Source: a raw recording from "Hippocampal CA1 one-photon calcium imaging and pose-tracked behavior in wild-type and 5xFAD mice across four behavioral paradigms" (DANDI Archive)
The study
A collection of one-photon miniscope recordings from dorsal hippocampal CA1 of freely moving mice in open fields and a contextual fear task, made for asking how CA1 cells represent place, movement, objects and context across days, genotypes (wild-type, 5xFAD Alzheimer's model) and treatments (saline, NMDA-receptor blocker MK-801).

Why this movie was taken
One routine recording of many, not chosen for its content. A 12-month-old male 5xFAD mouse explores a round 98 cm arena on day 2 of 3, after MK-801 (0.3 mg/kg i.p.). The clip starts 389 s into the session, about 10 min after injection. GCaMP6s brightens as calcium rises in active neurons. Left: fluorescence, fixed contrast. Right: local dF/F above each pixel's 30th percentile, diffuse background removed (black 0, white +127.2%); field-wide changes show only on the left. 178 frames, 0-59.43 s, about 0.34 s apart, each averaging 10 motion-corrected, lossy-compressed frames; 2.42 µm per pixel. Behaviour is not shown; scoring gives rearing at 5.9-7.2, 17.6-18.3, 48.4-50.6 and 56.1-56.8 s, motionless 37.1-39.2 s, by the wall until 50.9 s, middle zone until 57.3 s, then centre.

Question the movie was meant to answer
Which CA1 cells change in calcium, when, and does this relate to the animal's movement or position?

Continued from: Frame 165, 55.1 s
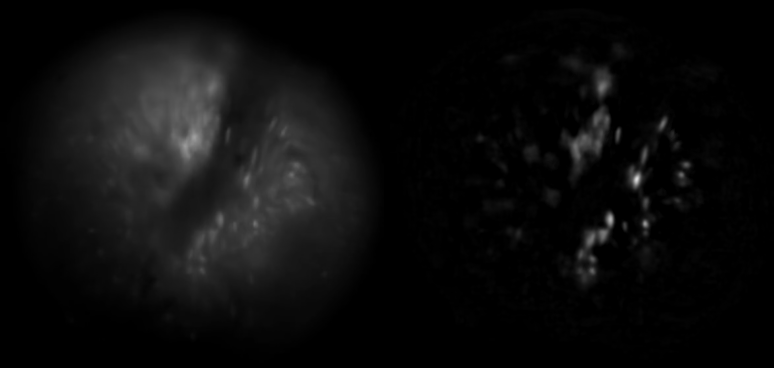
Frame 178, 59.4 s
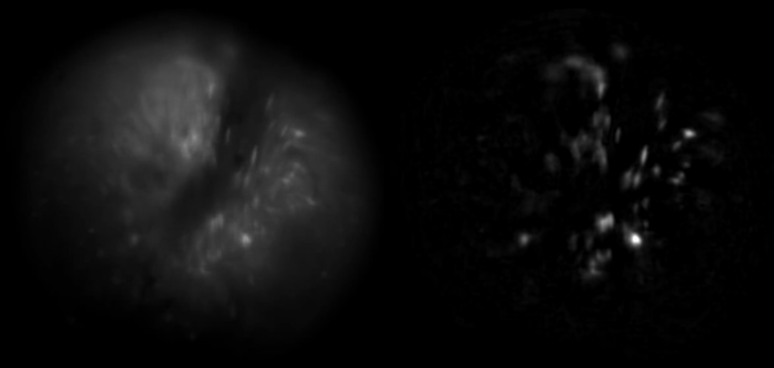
CA1 ends the clip with selective cell turnover, not a second runaway discharge. The patch beyond the old focus's upper end extends into an arc curving away from the dark band. The part nearest the band peaks at 56.4 s, while the curved limb keeps brightening until about 57.8 s, so activity passes along the arc before it fades. This looks like limited, sequential recruitment of cells or processes, while most of the old focus keeps clearing calcium; only a short strand on its band-facing side brightens again near 58 s.

Across the band, the soma that peaked near 54.4 s fades as a slender neighbour brightens, and by 57.1 s an adjacent cell matches it. Beside the long-active compact cell, near the band's lower end, a new neighbour switches on at 56.7 s, is very bright by 57.1-57.8 s and then declines. Its onset falls within rearing at 56.1-56.8 s, but the earlier mixed responses argue against rearing as a consistent drive.

After the mouse enters the centre at 57.3 s, slowing to about 3 cm/s, a lower-side soma and a far-side cell switch on by 58.8 s and strengthen by 59.4 s, when a small cell beyond the old lobe also appears. Place-tuned firing is plausible, but one entry cannot establish it or separate MK-801 from 5xFAD effects.

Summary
CA1 pyramidal cells turn excitatory input into bursts while inhibition keeps most neighbours quiet. GCaMP6s shows each burst as calcium that rises quickly and clears slowly; single cells here take about 3-9 s to lose half their signal. For the first 34 s this network passed activity between small sets of cells. It broadened around 9.4 s, thinned by 21.8 s, and was concentrated in a few strong cells by 29.5 s.

From about 34.9 s one group beside the dark band (a broad vessel, fold or poorly labelled strip) gained calcium without clearing. It clipped in raw fluorescence from about 36.3 s, reached roughly 200 µm across, moved its lower edge outward at about 15-20 µm/s and took in an outlying lobe by 41.0 s. Its summed signal peaked near 40.6 s. The upper part then cleared while the flank facing the band rose until about 43.6 s, and the whole halved in about 5 s, still bright at 46.0 s. No front crossed the tissue, which argues against a large spreading depolarization. Across the band, separate cells became active from about 40.3 s; one brightened until 45 s and then faded slowly. Turnover continued to 59.4 s, with a dim arc at the old focus's upper end.

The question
Partly. The movie shows clearly which cells change and when: scattered recruitment at 9.4 s, the elongated cell at 24.5-29.5 s, the focus at 34.9-46.0 s, and cells across the band from 40.3 s to the end.

The link to behaviour is suggestive. The largest recruitment, near 9 s, came during a run (12 cm/s), and the swap at 23.2-24.5 s came just before or at the start of the fastest run (15 cm/s). But a run at 11 cm/s from 16 to 18 s recruited few cells, and across the clip cell onsets follow speed only weakly. Rearing is inconsistent: cells were recruited during it near 49 and 56.7 s, but near 6 s recruitment began first and near 18 s there was little. The focus ignited during slow movement, before immobility at 37.1 s, and outlasted it. Some cells switched on around leaving the wall (51.0-52.7 s) and entering the centre (58.8-59.4 s), but each crossing happened once. Exact position is not given, so place tuning cannot be tested.

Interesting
1. A contained, slowly travelling calcium event (34.9-46.0 s). Its size, pace and plateau match the calcium microwaves reported in CA1 after viral GCaMP expression, also in a mouse model of Alzheimer's disease [PMC11265795]. In another recording of this same mouse a month earlier, a week after any MK-801, two similar events arose beside the same dark band within a minute, the larger one also moving toward its lower end. Acute MK-801 is therefore not required. One-minute clips of two other 5xFAD and two wild-type mice on MK-801 showed none this large. I am confident of the event and that it recurs; a microwave is the likeliest reading, but amyloid-related seizure-like discharge is not excluded, and that report used the synapsin promoter, not CAG. Test: LFP recording with imaging, lower excitation to avoid clipping, and wild-type and 5xFAD mice at lower virus titre or with sparse expression.

2. Few active cells elsewhere at the focus's height (38.3 s), then selective recruitment across the band from 40.3 s. This may reflect surround inhibition followed by release. Low confidence, because activity was already declining, the mouse was slowing to a stop and then moved again, and background removal could hide weak cells. Test: interneuron imaging across repeated events.

3. Late arc at the focus's upper end (55.1-59.4 s), brightening first near the band and about a second later along its curved limb, where the interior is less active. The margin may recover excitability before a depressed core, or separate cells may be firing. Low confidence. Test: longer recordings, with cell-resolved two-photon imaging.

